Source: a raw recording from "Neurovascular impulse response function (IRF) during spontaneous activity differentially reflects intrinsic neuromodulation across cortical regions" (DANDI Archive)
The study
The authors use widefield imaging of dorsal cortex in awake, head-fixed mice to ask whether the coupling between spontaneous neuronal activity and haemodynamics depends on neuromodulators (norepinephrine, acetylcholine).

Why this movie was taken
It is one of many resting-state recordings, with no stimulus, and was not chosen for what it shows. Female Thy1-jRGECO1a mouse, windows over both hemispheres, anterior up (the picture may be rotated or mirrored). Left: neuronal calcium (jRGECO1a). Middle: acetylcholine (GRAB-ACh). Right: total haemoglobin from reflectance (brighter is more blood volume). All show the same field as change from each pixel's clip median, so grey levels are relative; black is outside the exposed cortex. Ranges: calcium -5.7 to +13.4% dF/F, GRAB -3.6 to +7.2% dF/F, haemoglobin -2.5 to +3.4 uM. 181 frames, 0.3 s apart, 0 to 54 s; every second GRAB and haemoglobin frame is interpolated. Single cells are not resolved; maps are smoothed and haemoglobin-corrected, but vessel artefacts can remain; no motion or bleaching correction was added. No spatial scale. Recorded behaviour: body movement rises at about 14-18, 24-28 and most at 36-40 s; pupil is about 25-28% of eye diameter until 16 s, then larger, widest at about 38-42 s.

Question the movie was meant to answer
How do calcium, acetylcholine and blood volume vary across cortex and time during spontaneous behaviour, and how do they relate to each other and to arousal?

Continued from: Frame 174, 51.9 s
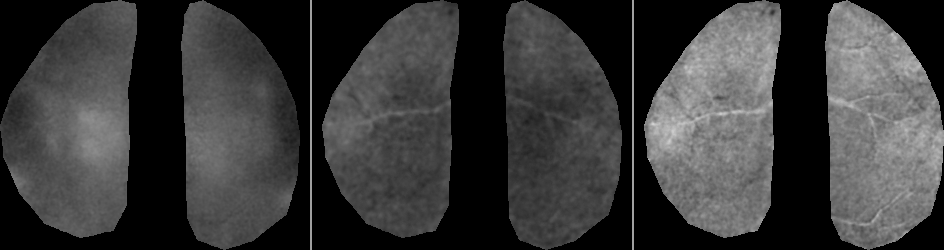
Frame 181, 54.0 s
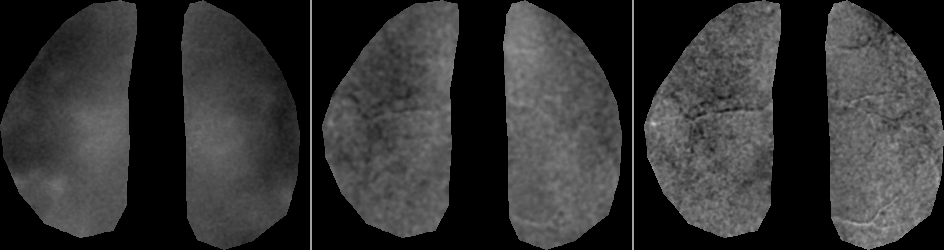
Neurons end the recording alternating between medial and lateral cortex about once every two seconds. Medial activity lasts until 52.5 s while lateral neurons stay low, then gives way by 52.8 s to lateral patches on both sides. In one hemisphere, a deep anterolateral trough broadens by 53.4 s, beside a lateral focus that strengthens at 53.7 s and vanishes by 54.0 s as medial neurons recover bilaterally. Mutual inhibition or alternating thalamic drive could produce this exchange. Body movement is again about three times its resting level, as in the second bout, yet medial calcium rises less than 2%. The limb areas are therefore not driven by movement amount alone; its kind, or the smaller pupil and lower acetylcholine, may matter.

Acetylcholine reaches its median by 52.2 s, sinks by 53.4 s and rebounds by 54.0 s, strongest in anterior medial cortex of the opposite hemisphere. Its final rise comes while blood volume falls, so residual haemoglobin signal fits poorly; basal forebrain output probably fluctuates.

The lateral filling fades after 52.2 s, and blood volume is slightly low by 54.0 s, most in the hemisphere that fired laterally. Dilation there has probably ended, perhaps with noradrenergic constriction. Any response to the 53.7 s burst would come later. Paired vessel edges at 53.4 s, also faint in calcium, suggest slight motion.

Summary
Excitatory neurons set fast local patterns, basal forebrain axons bathe cortex in slower, broader acetylcholine, and arterioles answer strong local activity about a second later against wider swings in blood volume. During quiet (0-14 s), lateral neurons in both hemispheres cycled between bursts and troughs, interrupted by a small bilateral medial burst at 5.1 s, while acetylcholine rose and fell over seconds. Movement added strong activity in medial mid-cortex, probably limb sensorimotor areas: bursts peaking at 15.6 and 17.4 s, an intense focus at 25.8 s, and firing held from 35.7 to 40.8 s, strongest on both sides at 39.9 s. Acetylcholine rose broadly with each bout. Blood volume dipped near the midline around bouts, then filled medial mid-cortex, most at 39.0-39.6 s and still high at 41.1 s as neurons fell quieter. Medial neurons burst again at 42.0 and 43.8 s while movement was still subsiding; acetylcholine drained by 47.4 s, and lateral cycling returned, its strongest burst at 49.2 s followed by local filling to 51.0 s.

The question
The movie answers partly. Calcium is fast and regional, mainly lateral in quiet, with strong medial activity added in movement. Acetylcholine is broader and slower and follows movement, whisking and pupil, as cholinergic axons do in other mice (PMC10238096), but it also fluctuates at rest and fell at 18.6 s while the pupil stayed enlarged. Medial blood volume follows local calcium best after 0.6-1.2 s (correlation 0.6-0.8). Lateral blood volume barely follows over the whole clip, despite a clear response to the 49.2 s burst, and anterior medial blood volume runs weakly opposite, so calcium alone does not predict it. Whether acetylcholine or norepinephrine alters coupling remains open: norepinephrine was not measured, this is one animal with three main bouts, and residual haemoglobin signal, interpolation and motion limit timing.

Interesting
1. Similar movement brought very different medial firing: at 24-28 s body movement of 14-15 mV came with medial calcium 2-6% above its usual level, but at 52-54 s movement of 14.6 mV came with none on average, with a smaller pupil and lower acetylcholine. The kind of movement or arousal might gate limb cortex. Confidence is moderate for the pattern, low for the cause; track each limb on video, and manipulate cholinergic input.

2. Medial filling coincided with anterior emptying (27.0-27.6, 40.2-42.0 s), and midline vessels darkened abruptly as movement or bursts began (15.6, 35.4 s). In another recording of this mouse such darkening also came with movement but little medial calcium. Meningeal deformation occurs during locomotion in mice (PMC10942541), so motion or venous compression might explain the abrupt darkening, and noradrenergic constriction the slower anterior emptying. Confidence is moderate for the regional opposition, low for the mechanism; image norepinephrine and arteriole diameter with brain motion, and block alpha-adrenergic receptors.

3. In quiet, GRAB-ACh and blood volume rose and fell together without delay (correlation 0.68 and 0.45 in the two hemispheres, 0-14 s), and did so in two other recordings. Residual haemoglobin signal or a shared arousal drive could explain this, so small resting acetylcholine swings are less certain than the large movement rises and the fall by 47.4 s. Confidence is good for the covariation, low for its cause; repeat with an acetylcholine-insensitive sensor.

